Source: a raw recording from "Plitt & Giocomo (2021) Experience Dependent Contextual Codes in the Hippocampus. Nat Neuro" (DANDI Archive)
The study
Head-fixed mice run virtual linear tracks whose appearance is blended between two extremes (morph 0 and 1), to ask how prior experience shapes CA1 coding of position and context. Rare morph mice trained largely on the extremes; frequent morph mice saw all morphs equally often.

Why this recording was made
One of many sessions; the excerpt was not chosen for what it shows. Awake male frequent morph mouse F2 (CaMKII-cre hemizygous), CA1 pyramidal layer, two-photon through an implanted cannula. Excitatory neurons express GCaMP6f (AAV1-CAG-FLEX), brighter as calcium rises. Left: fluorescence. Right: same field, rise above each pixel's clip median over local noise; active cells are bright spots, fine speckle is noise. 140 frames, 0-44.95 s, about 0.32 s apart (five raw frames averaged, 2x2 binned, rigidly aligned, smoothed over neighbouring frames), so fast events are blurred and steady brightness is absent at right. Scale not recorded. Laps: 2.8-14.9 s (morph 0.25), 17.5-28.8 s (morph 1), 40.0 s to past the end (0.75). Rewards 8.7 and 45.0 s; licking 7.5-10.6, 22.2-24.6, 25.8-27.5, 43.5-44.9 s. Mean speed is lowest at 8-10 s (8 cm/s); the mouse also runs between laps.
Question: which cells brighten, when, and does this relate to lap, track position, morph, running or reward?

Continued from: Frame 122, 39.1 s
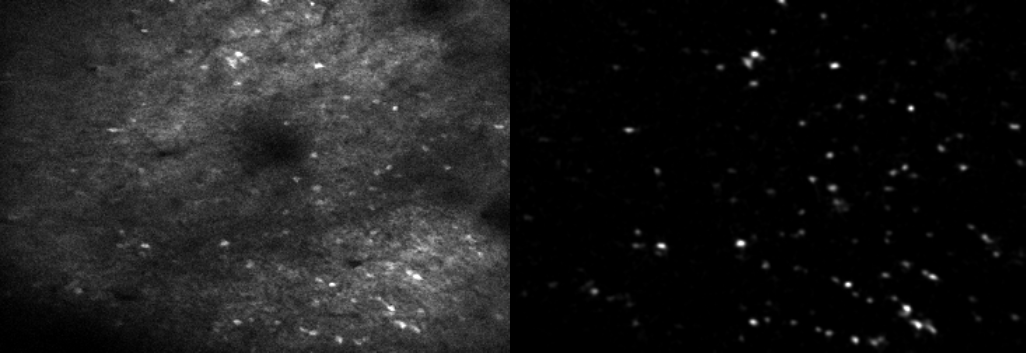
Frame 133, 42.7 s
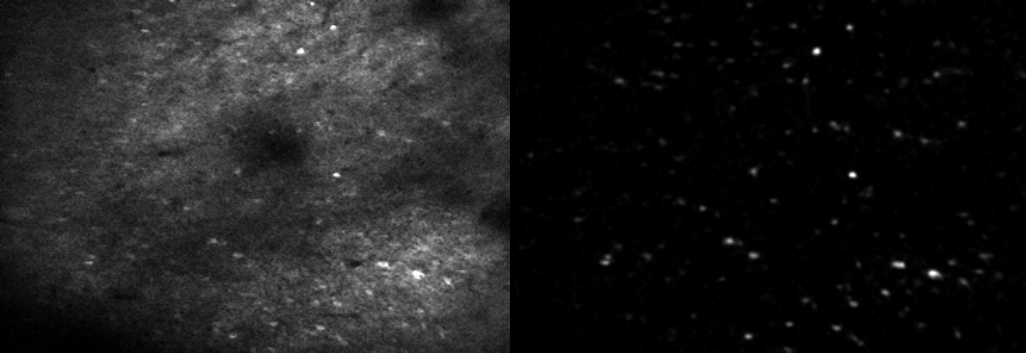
CA1 releases most of its intertrial set as the mouse enters the morph 0.75 track at 40.0 s, then thins to about 25 bright somata, few of them strong. The lower cluster in the brighter patch, the group beyond the central gap and two somata far from the patch dim between 39.8 and about 42 s. A vessel-side pair peaks near 39.8 s and takes over a second to fade, so its firing or slow GCaMP6f decay outlasts entry. Onsets are as few here as around the other track entries, and the mouse averages 62 cm/s, so slowing cannot explain the dip.

The first recruits are two somata low in the patch and one far from it, strong around 40.7-41.4 s. One low in the patch also fired at 19.1 s on morph 1, at a similar position (about 65 cm now, 85 cm then). From about 41.7 s a patch soma brightens where another was active from 19.7 s on morph 1, both starting near 100-120 cm. It lies slightly apart from the intertrial cell still dimming beside it. These repeats fit place fields shared by two morphs, or time since entry. A neighbour joins it, and somata between the gap and the patch and beyond the gap are strong by 42.7 s. All precede licking (43.5 s). The faint streaks are probably motion.

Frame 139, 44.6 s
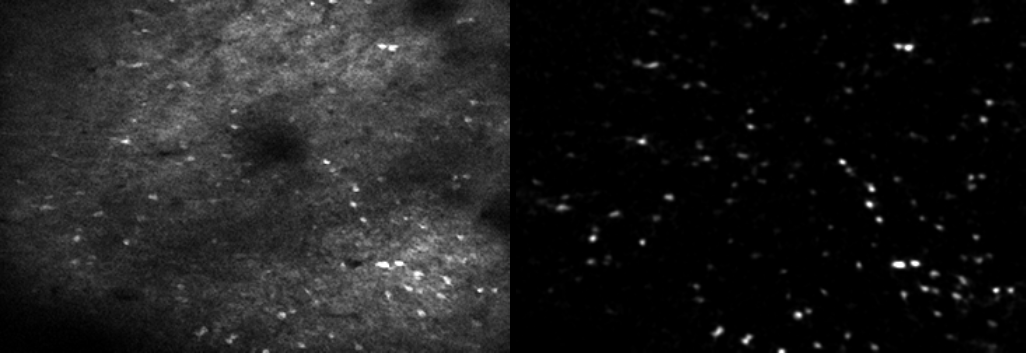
CA1 rebuilds and then enlarges its active set as the mouse starts licking (43.5 s) on the morph 0.75 track, ending the dip seen at 42 s. Bright somata rise from about 30 to about 60. The first morph 1 bout brought thinning, so licking has no fixed effect on how many cells fire.

Onsets straddle lick onset. In the brighter patch, the soma bright since 42 s begins to fade after 43.7 s, while the neighbour that joined it by 42.7 s strengthens and is itself joined by another from 43.3 s; these two then form a bright pair. A soma in the dimmer margin is visible by 43.3 s, peaks around 43.7-44.0 s and wanes. Between the gap and the patch, the soma bright at 42.7 s fades as a row of spots comes on stepwise: two at 43.7 s, another by 44.0-44.3 s and a fourth by 44.6 s. Their separate onsets suggest neighbouring cells rather than one process.

An adjacent pair beyond the gap is faint at 44.3 s and bright at 44.6 s. A soma near the gap that fired at 22.0 s on morph 1 is bright again by 44.6 s, both at about 245 cm, so position may set its timing. Since reward comes at 45.0 s, delivery cannot have started these rises; position, slowing, licking or anticipation could.

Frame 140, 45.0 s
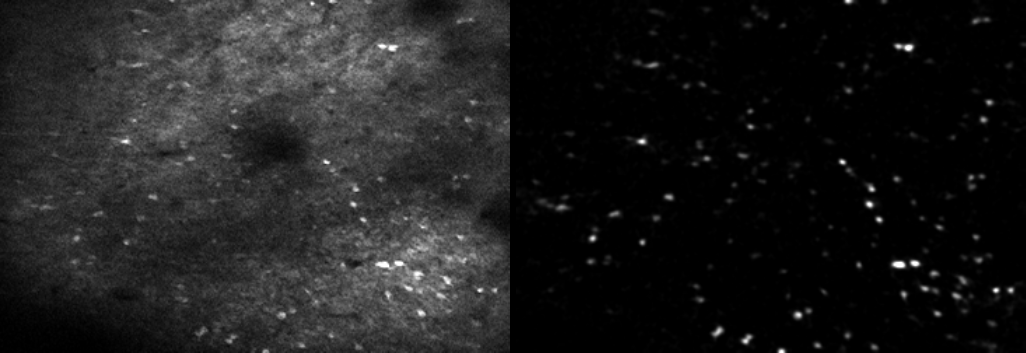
CA1 holds essentially the same active set as the reward arrives at 45.0 s. The bright pair in the brighter patch, the row between the gap and the patch, and the pair beyond the gap all stay strong. Small brightness differences elsewhere are no larger than frame-to-frame flicker, and frame smoothing makes these last frames more alike. Because the clip ends at delivery, any reward response would come too late to be seen. A faint link between two spots in the row leaves a shared process possible, though their separate onsets still favour neighbouring cells.

Over the whole clip, turnover continued on all three tracks, between laps and during licking, so neither reward nor licking is needed to drive it. Most bright somata brightened strongly only once, but about 20 did so on both the morph 0.25 and morph 1 laps. Those peaked typically about 50 cm apart along the track, against about 115 cm expected if cell identities were shuffled, so part of the sequence is tied to track position, or to time since entry, across morphs. The few cells shared with morph 0.75 point the same way but are too few to test. With one pass per morph, cells seen on only one lap cannot be called morph-selective; that needs repeated laps.

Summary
CA1 pyramidal cells represent position and context by which of them fire. Each burst admits calcium, so GCaMP6f brightens quickly and fades over about a second or more. Throughout the clip, small, scattered groups of somata replaced one another, mostly with staggered onsets, while most of the layer stayed near baseline.

On morph 0.25 (2.8-14.9 s), turnover ran through slowing, licking and reward, fell to about 20 bright somata at 10.0-10.3 s and resumed as licking ended. The set grew before morph 1 (17.5 s), then shrank within about a second of entry as few new cells came on. On that track, strongly active cells dipped near 19.7 s, recovered around 20.0 s, thinned moderately by 23.6 s during unrewarded licking and refilled; most late-lap cells dimmed by 28.1 s, leaving a second deep lull near 29 s. New cells kept appearing in turn between tracks until 40.0 s. On morph 0.75, activity dipped near 42 s and grew again during licking, before reward at 45.0 s.

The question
The movie answers this partly. Cells brighten in changing sets, during and between laps. Part of the sequence is tied to track position: about 20 somata fired on both the morph 0.25 and morph 1 laps, typically about 50 cm apart (about 115 cm if identities are shuffled). Examples fired at 4.5 and 19.1 s (about 80 cm), 8.4 and 24.3 s (280-310 cm), and, on morphs 1 and 0.75, 22.0 and 44.6 s (about 245 cm). Time since entry matches nearly as well, and at least one soma fired at quite different positions on two laps. Many rises preceded licking or reward (7.4, 22.0 and 44.6 s), so neither is necessary. A few cells rose just after reward (9.4 s), but the second delivery ends the clip. Overall activity did not follow running speed: one deep lull came at the slowest running, the other at about 30 cm/s. Most cells fired strongly only once, but with one pass per morph that cannot be read as morph selectivity; in another session from this mouse, two laps of the same morph also shared only a minority of their active cells.

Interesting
1. Some cells fired at similar positions on tracks of different morph. CA1 may keep part of its map across morphs in this mouse. Confidence is moderate for the repeats, low for position over elapsed time. Test: many laps per morph, with variable speed, comparing alignment to position and to time since entry.

2. CA1 kept producing new active cells for about 11 s between tracks (28.8-40.0 s), with no licking or reward. This could be an internally timed or distance-ordered sequence; in other mice, CA1 sequences anchored to reward extend sparsely into the period between laps (PMC12229899). I am confident of the turnover, unsure of any fixed order. Test: compare cell order across many long intervals, aligned to time, distance or last reward.

3. Few cells switched on around each track entry (2.8, 17.8 and 40-42 s), and onsets almost stopped before the morph 1 exit (28.5 s) but not before the morph 0.25 exit. CA1 might pause recruitment at some boundaries, or fields may be sparse there. Confidence is low to moderate. Test: infer spiking from unsmoothed frames and align it to repeated boundaries, with speed matched.

4. Nearby somata peaked within 0.5 s of each other about 30% more often than shuffled cells, as in the cluster at 13.9 s and the pairs and row at 45.0 s. Shared input is possible, but signal spread or one process split into spots could explain it. Confidence is low. Test: extract single cells with neuropil correction and compare correlation with distance.

